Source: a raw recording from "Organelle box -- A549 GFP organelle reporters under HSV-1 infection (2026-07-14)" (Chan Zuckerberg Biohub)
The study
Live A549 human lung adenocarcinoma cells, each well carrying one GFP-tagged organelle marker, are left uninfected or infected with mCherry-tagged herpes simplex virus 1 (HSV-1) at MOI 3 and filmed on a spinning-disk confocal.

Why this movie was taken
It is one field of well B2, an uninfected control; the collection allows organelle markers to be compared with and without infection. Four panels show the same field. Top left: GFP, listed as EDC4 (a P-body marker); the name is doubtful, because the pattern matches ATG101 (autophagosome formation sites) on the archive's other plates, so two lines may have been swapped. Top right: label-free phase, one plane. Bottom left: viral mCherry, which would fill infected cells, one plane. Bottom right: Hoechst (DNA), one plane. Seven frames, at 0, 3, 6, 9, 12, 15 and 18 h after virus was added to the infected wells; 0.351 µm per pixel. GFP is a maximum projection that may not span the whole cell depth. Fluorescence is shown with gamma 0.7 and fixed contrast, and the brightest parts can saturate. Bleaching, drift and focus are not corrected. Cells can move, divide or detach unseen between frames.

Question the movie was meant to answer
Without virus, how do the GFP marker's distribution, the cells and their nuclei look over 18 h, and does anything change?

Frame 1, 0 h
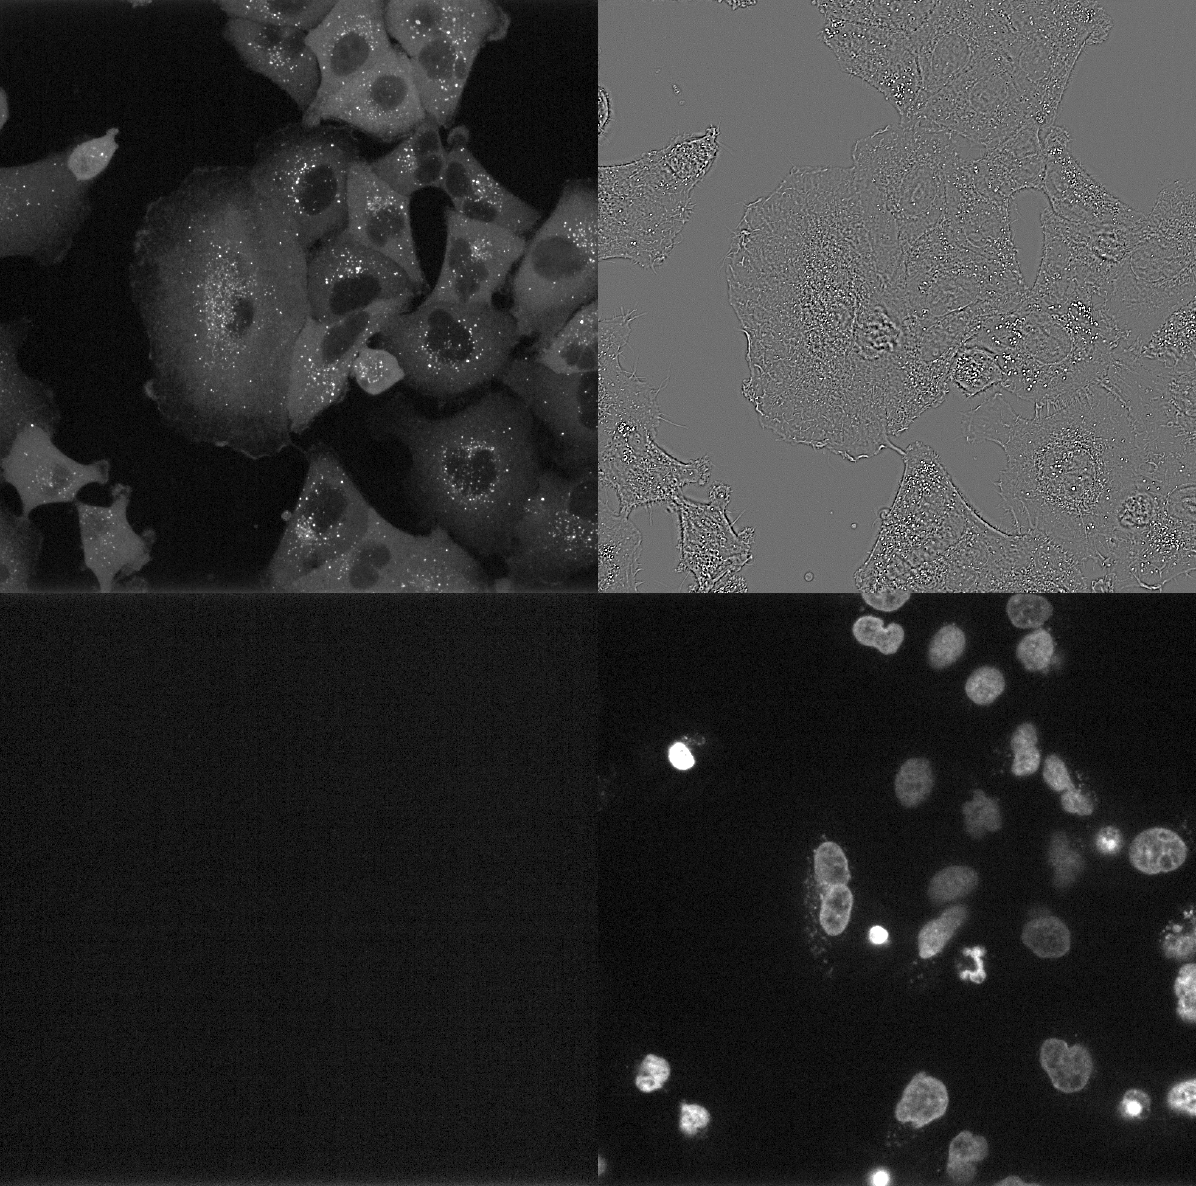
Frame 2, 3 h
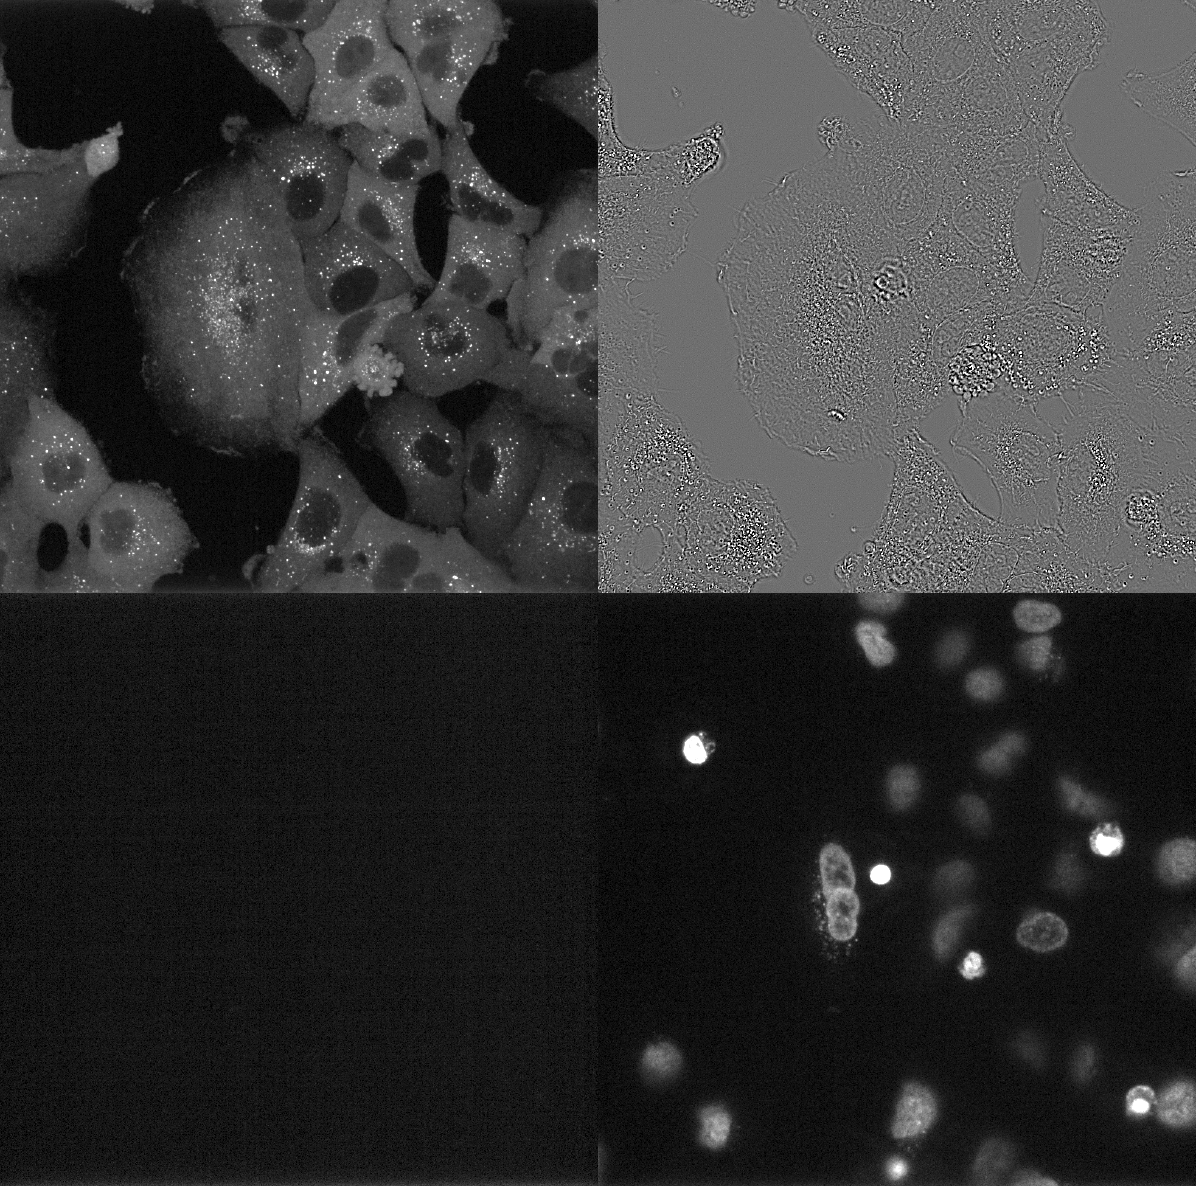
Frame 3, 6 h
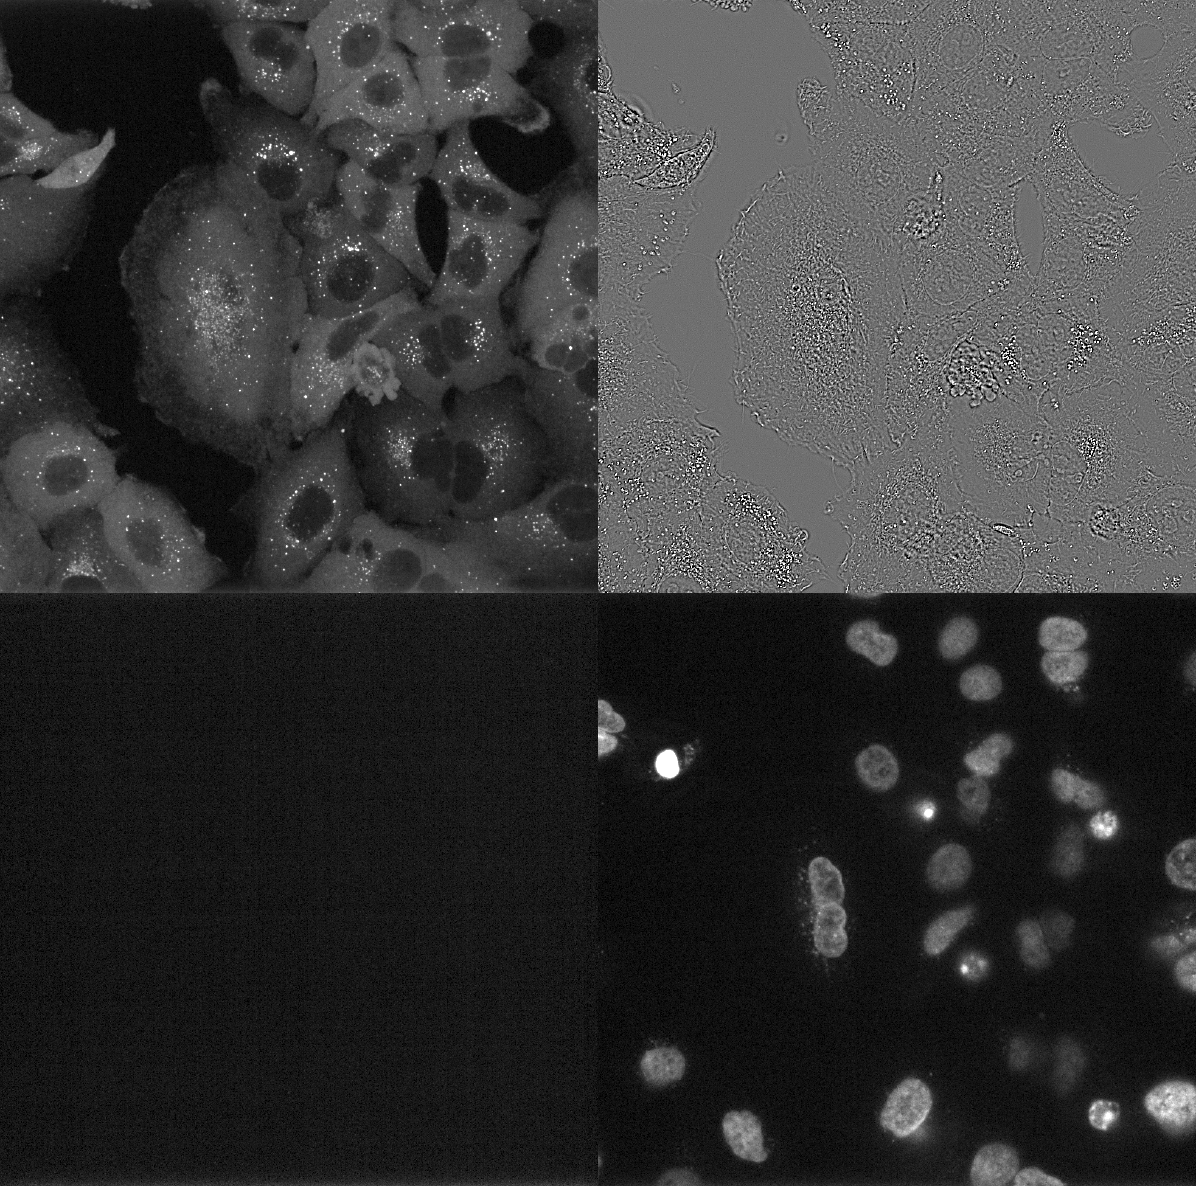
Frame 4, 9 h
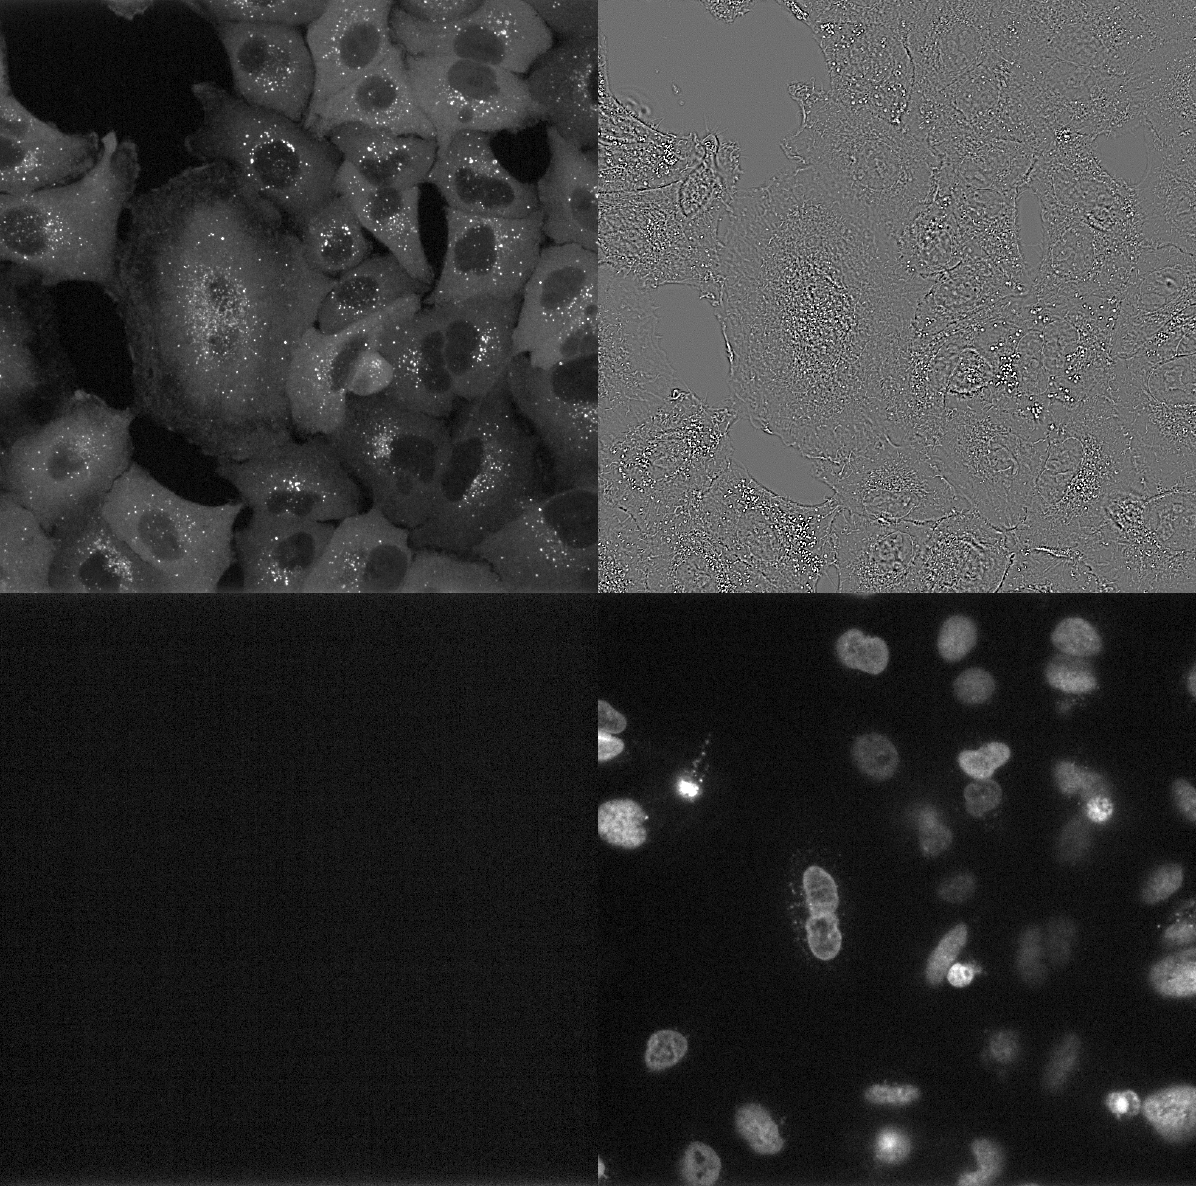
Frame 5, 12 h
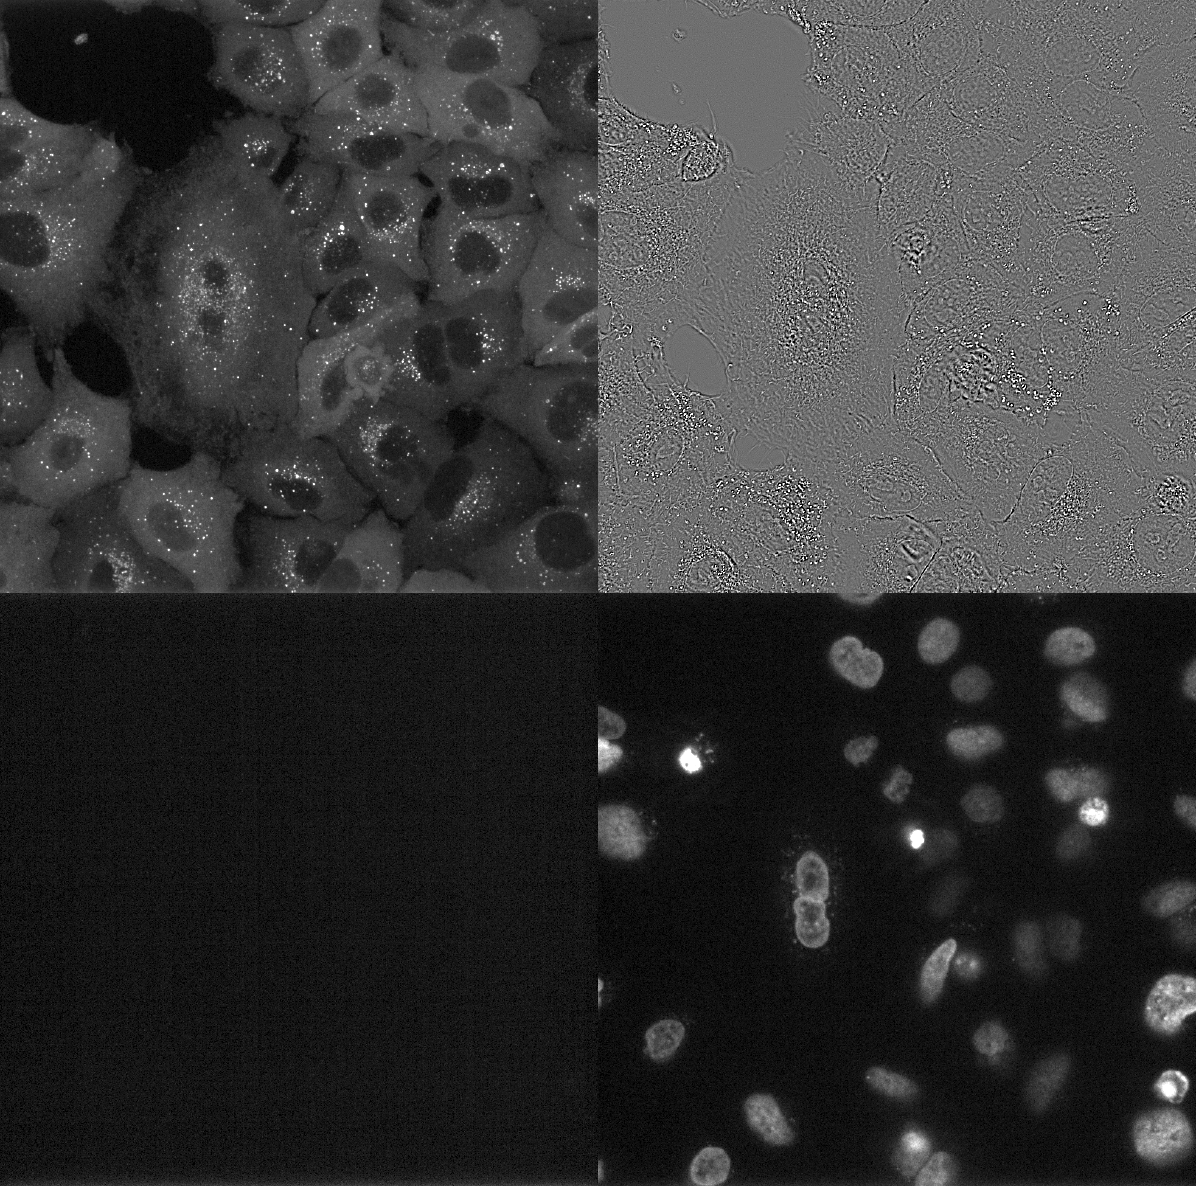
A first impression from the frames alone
Possible cell-in-cell (entosis-like) structure: a compact body that blebs, smooths, blebs again and keeps its GFP beside a narrow, bent nucleus. Seen: the body has irregular condensed chromatin at 0 h, blebs at 3-6 h, is smooth at 9 h, blebs again at 12 h and is smooth with dense DNA at 15-18 h, holding GFP throughout. From 9 h a narrow nucleus, crescent-shaped or tapered at 12-18 h, lies directly against it. Known: in entosis an internalised cell can stay intact for hours and bleb through its own actomyosin while it deforms the host nucleus into a crescent; mitotic rounding can promote such internalisation. Inference: this would explain both the repeated blebbing and the retained contents, which the notes left as slow death or mitotic stall. Against it, the neighbouring nucleus was already elongated at 0-3 h, and one-plane DNA with projected GFP cannot separate inside from on top.

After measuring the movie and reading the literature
Long-lived blebbing cell; engulfment by neighbour not shown
One small rounded lung cancer cell looked blebbed in three of seven snapshots over 18 hours while keeping its contents, and no thick rim of its neighbour was found around its open side, though a very thin covering could not be ruled out.

The tests that would decide this, a z-stack or membrane label for enclosure and a caspase or integrity dye for death, cannot be run on these movies. What follows concerns one cell in seven snapshots.

A compact GFP-filled cell beside the giant cell is present in 7 of 7 frames. It is blebbed in three (3, 6 and 12 h) and smooth or angular in four, in both GFP and phase. Its GFP stays 1.00-1.33 times that of the bright adjacent cell. The first reader described the body correctly. Sampling every 3 h cannot say how many blebbing episodes occurred.

The adjacent nucleus is narrow, but 'crescent' goes too far. Its aspect ratio was already 2.2 at 0 h, when the body lay over bare substrate; later it is 2.9, 2.5, 2.15 and 3.0, and solidity is 0.94 at both ends of the film. The body's chromatin changes at 6 and 12 h are partly focus.

Is one cell inside the other? The candidate host is about twice as bright as the cell on the far side. On the body's right half, GFP falls to substrate or dim-neighbour level at 97-100% of angles in every frame. A ring outside the body is at host level at 8-33% of angles, against 69-100% round the host's own nucleus. Adding artificial rims to the pixels shows the limit: about 1.8 µm would usually be seen, less surely when body and host are equally bright (6 and 12 h), whereas 1 µm or less would be missed. Thick enclosure is therefore not supported; thin enclosure is untested. At 3-6 h, separate blebs projecting over substrate make early enclosure unlikely. Against my reading, the nucleus slightly overlaps the body at 9, 12 and 18 h, so late or partial invasion keeps about 12%. The GFP projection could itself make stacked cells look nested.

The favoured reading, at about 65%, is a rounded, poorly spread cell lodged against its neighbour. Slow death (about 20%) is a serious rival because the nucleus stays small and dense. The horseshoe chromatin at 0 h may be mitotic or dying; viability, cause of blebbing and origin are all inferred.

None of five other movies shows the same combination or an evident cell-in-cell, by eye. One of three uninfected ones has a GFP-retaining cell with lasting blebs, though with a larger nucleus.

There is no source paper. The nearest opened study shows mitosis-driven entosis in adherent cells, and detached cells lying on a monolayer for hours that very rarely penetrate it (PMC5505699). Nothing new remains beyond one undiagnosed example; the archive's 3D stack could settle it.

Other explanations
1. Slow or abortive death without engulfment (about 20%). For: condensed DNA, small nucleus, repeated blebbing. Against: GFP ratio stays 1.00-1.33 in 7 of 7 frames, outline becomes smooth again, a GFP-dim area coincides with the DNA at 6 and 12 h. No death marker, so untested.
2. Late or partial invasion, 9-18 h (about 12%). For: the body moves against the nucleus, which is narrowest at 9 and 18 h; slight overlap at 9, 12, 18 h; thin rims undetectable. Against: no thick rim; aspect ratio back to 2.15 at 15 h; no lasting concavity.
3. Full entosis already at 0-6 h (about 3%). Against: open side over bare substrate and freely projecting blebs; a thin host film following each bleb is not strictly excluded.
4. Artefact: the GFP projection can by itself make stacked cells look nested and hide thin rims; single-plane DNA explains part of the chromatin changes. It does not explain the blebs, seen in GFP and single-plane phase.
5. Bright-Hoechst debris: unlikely; one such object at main (510,245) lasts 18 h with no matching GFP body.

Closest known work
Nearest opened: PMC5505699 (passages), Durgan 2017, mitosis-driven entosis in adherent cells, chiefly Cdc42-depleted 16HBE. Same: adherent epithelial cells, possible mitotic-looking chromatin. Differs: internalisation was shown there by confocal and CLEM; not shown here. It also reports detached interphase cells laid on a monolayer that persist over 8 h and very rarely penetrate, close to the favoured reading.
PMC9102690 (opened, passages), review: invading cells bleb; internalised cells can stay viable for hours and escape. Differs: no vacuole seen here.
PMC10907354 and PMC7563411 (not opened, abstracts): crescent host nucleus and entotic vacuole as features; neither is shown here.
PMC13286362 (not opened, abstract): rounded, low-adhesion, contractile, blebbing cancer cells.
PMC3006339 (not opened, abstract): slippage or death after drug-induced mitotic arrest; relevant only if the 0 h figure is mitotic.
Three searches returned no directly matching A549 paper. Left as new: nothing beyond one undiagnosed example.

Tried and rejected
A check failed on a code error; redone as a check. Crescent test by solidity and aspect ratio: no lasting concavity. Angular rim test with the host nucleus as control. On checking, that control did not test thin rims, so artificial rims were injected: about 1.8 µm is detectable, about 1 µm or less is not; an earlier statement that early entosis was 'effectively excluded' is softened. The earlier description of the A_2_0 cell's final nucleus as 'ordinary' is withdrawn, as its Hoechst is out of focus. DNA sharpness as depth and integrated DNA as ploidy: rejected (confounded, saturated, one plane). Zooms of look-alikes in A_2_8, A_2_0, B_2_3 and D_2_2: no evident enclosed cell. Centres and reference patches were chosen by hand; no statistics claimed for one body.

